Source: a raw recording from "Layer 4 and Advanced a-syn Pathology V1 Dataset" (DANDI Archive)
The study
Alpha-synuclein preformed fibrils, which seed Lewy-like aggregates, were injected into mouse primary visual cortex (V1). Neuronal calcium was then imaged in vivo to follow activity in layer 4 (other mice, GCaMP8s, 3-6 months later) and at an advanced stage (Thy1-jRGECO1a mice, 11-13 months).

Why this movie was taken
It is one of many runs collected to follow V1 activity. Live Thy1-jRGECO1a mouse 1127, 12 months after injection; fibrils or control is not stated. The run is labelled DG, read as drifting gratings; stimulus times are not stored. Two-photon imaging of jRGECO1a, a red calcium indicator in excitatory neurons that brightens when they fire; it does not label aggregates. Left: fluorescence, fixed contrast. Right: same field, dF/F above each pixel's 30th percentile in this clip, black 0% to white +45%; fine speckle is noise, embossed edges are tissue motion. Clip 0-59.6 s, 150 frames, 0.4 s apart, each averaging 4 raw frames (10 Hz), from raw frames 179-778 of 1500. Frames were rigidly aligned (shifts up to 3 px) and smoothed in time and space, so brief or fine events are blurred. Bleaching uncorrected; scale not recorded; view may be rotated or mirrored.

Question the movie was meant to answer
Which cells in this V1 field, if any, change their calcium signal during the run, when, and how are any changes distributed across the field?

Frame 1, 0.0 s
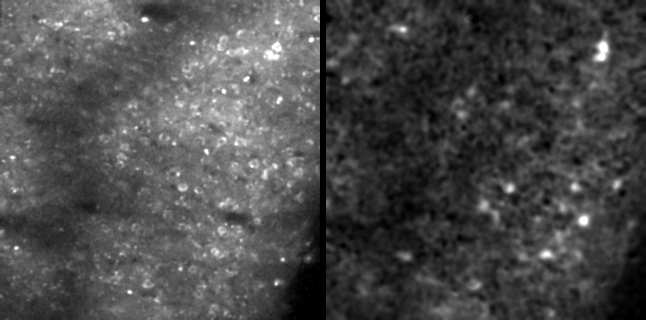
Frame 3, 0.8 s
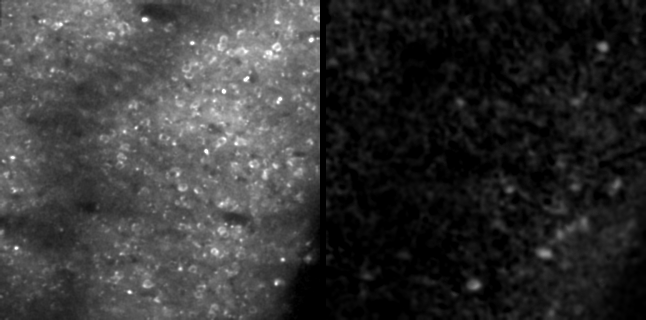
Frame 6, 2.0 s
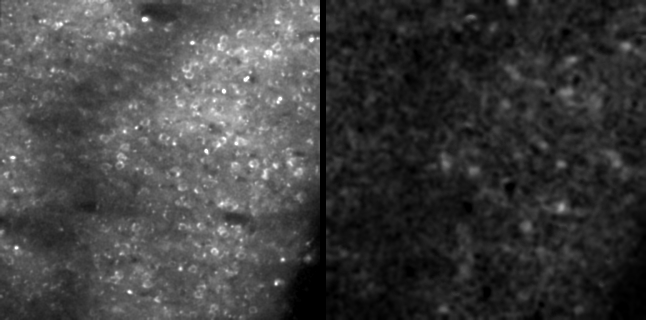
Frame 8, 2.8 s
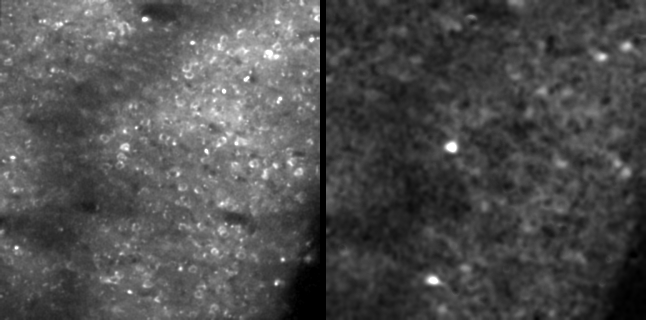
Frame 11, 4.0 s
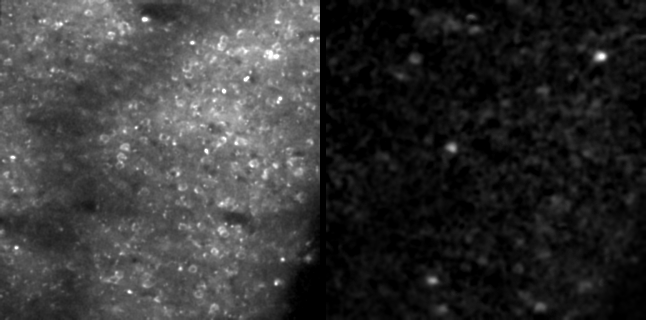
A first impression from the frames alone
The identity of the active ensemble seems to repeat every 8 cycles (about 32 s), on top of the 4 s rhythm. Seen in frames: several burst pairs 32 s apart recruit the same cells. At 6.8 and 38.8 s the same upper-border and upper far-edge somata rise with the pair, plus a soma toward the far lower edge. At 11.6 and 43.6 s the central neuron, a soma below it toward the far edge and several weaker close-up cells recur in the same places. At 0.0 and 32.0 s the compact upper far-edge group and that same far-lower soma recur. At 3.2 and 35.2-35.6 s one small soma between the dark band and the upper far edge joins the pair. At 15.2 and 47.6 s the same diffuse, star-like central patch appears. At 27.2 and 59.6 s the same upper far-edge trio recurs. In the kymograph the lower-edge neuron is broadly strong or weak in the same positions (weak 7/39, strong 11/43, weaker 19/51, strong 23/55 s). The notes treated the partners as merely variable. Inference: a fixed-order set of eight 4 s conditions, as in eight grating directions, would explain this and makes spontaneous rhythm much less likely. It would also allow tuning order to be read without stimulus logs. Misses: the central partner differs between 27.2 and 59.6 s, the lower-edge neuron is weak at 27 but strong at 59 s, and haze is high at 3 s but low at 35 s. Less than two repeats are visible and the match was found after the fact.

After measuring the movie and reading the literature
Active cell groups repeat every eight 4-second cycles
In this mouse's visual cortex a slightly different group of cells lights up every 4 seconds, and similar groups come back in the same order 32 seconds later, as expected if eight visual stimuli were being shown in a fixed loop.

What could not be tested comes first: there is no stimulus log, no unstimulated run and only 600 of 1500 raw frames, so the cause is inferred and fewer than two repeats are seen.

Every 4 s a subset of neurons in this visual cortex field brightens together. The first reader proposed that membership repeats every eight bursts. It does. After subtracting local neuropil, each cell's average 4 s response and the population mean, bursts eight cycles apart are more alike than at any other spacing (p=0.0003; p=0.0007 corrected for window choice). All 7 available pairs are positive, and the burst 32 s away is the best match in 13 of 14 comparisons with one set of cells and 10 of 14 with another. Between responses the match vanishes. About one cell in six carries it: 33 and 27 of 200 repeat closely, against 5.5 by chance. It survives removing the 50 strongest cells, halving the field and regressing motion. Between-cell regions show a small trace (p=0.011), one early analysis gave lag 11 equal weight, and the lower-edge neuron offered as support repeats poorly (r=0.38). Averaging and smoothing act over about 1-2 s and cannot make a 32 s match.

The eight conditions also form four similar pairs (p=0.006 in the response window, 0.066 on whole cycles). They may be opposite directions of one orientation; that is inference.

In the same mouse a month earlier (431), lag 8 and the predicted pairing both recur (corrected p 0.0013-0.0027), though best matches are only 2-5 of 14 and lag 8 is weak in the main clip's own window. The pairing test fixes cycle parity only. The other 4 of 5 movies, including another session of this mouse, do not show a reliable effect. Noise can hide it, so these are misses and not disproof, but I claim the loop only for this mouse and show it in two of its three sessions. The 4 s phase differs between mice.

The best explanation is a fixed eight-stimulus loop driving tuned cells (about 92%), most simply eight grating directions (about 77%). Spontaneous rhythm, motion and randomised order fit poorly.

This is ordinary visual physiology. Tuned responses to eight directions are published for Thy1-jRGECO1a mice (PMC6181368), and fixed grating sequences are standard (PMC8397766). What remains new is only that condition order may be rebuilt in an unlogged recording. Nothing here bears on synuclein pathology, because this mouse's injection is unknown. The full run or a log would settle it.

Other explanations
1. Fixed loop of eight stimuli other than eight directions (e.g. four orientations x two frequencies): about 15%, included in the 92%. The four-pair structure fits it equally well.
2. Spontaneous rhythm with chance recurrence: about 3%. Against: corrected p=0.0007, 7 of 7 pairs, exact 4.00 s period, pairing transferred to 431. For: no unstimulated control clip.
3. Motion, focus or processing artefact: about 2%. Against: shifts <=0.4 px, unchanged after motion and global regression, absent between responses. For: small effect in between-cell ROIs (p=0.011), perhaps out-of-focus cell signal.
4. Randomised blocks that happened to repeat: about 2%. Against: 13 or 10 of 14 best matches lie exactly eight cycles away. For: 4 of 5 other clips show no lag 8.
5. Three always-active cells alone: rejected; survives removal of 50.
6. Ascending or constant-step direction order: disfavoured; puts opposite directions at lag 4, which is not raised (z -0.3, -0.6).

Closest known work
PMC6181368 (nearest; passages opened): Thy1-jRGECO1a mice shown gratings in eight directions, with tuned V1 responses over 5 trials. Same: indicator line, eight directions, cell-specific repeatable responses. Differs: logged stimulus, anaesthetised, no fibrils.
PMC8397766 (passages opened): gratings shown as 8 repeats of a 12-direction sequence in order, 2 s on and 4 s off, responses stable across weeks. Same: fixed-order loop. Differs: 12 conditions, GCaMP6s, logged.
PMC8643497 (opened; the search words matched only references): cortical dysfunction after striatal alpha-synuclein seeding; different question.
PMC11785254, PMC7092962: openings only; background.
Left as new: only that an eight-item order can be recovered from this unlogged recording. No new biology.

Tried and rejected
- Lag test with linear detrend: swamped by slow drift in 431 and 434; repeated with polynomial and motion regression and corrected for window choice.
- Registering 436 to 431/434: no convincing match. 431 and 434 overlap only coarsely (local r 0.15-0.27), so same-cell transfer was not tested.
- Full 8x8 similarity transfer: failed to pick the right rotation (431: 0.58 at rotation 0, 0.66 at rotation 6).
- Lower-edge neuron as evidence: too weak (r=0.38).
- Not possible here: the full 1500 frames (lags 16, 24, 32), the stimulus log, an unstimulated run.
- Processing check: 4-frame averaging and 1-2-1 smoothing spread signal over about 1-2 s and cannot create a 32 s match. I used the left panel, so the 30th-percentile baseline and the right panel's clipping play no part. The 600-frame excerpt limits the test to 7 pairs.

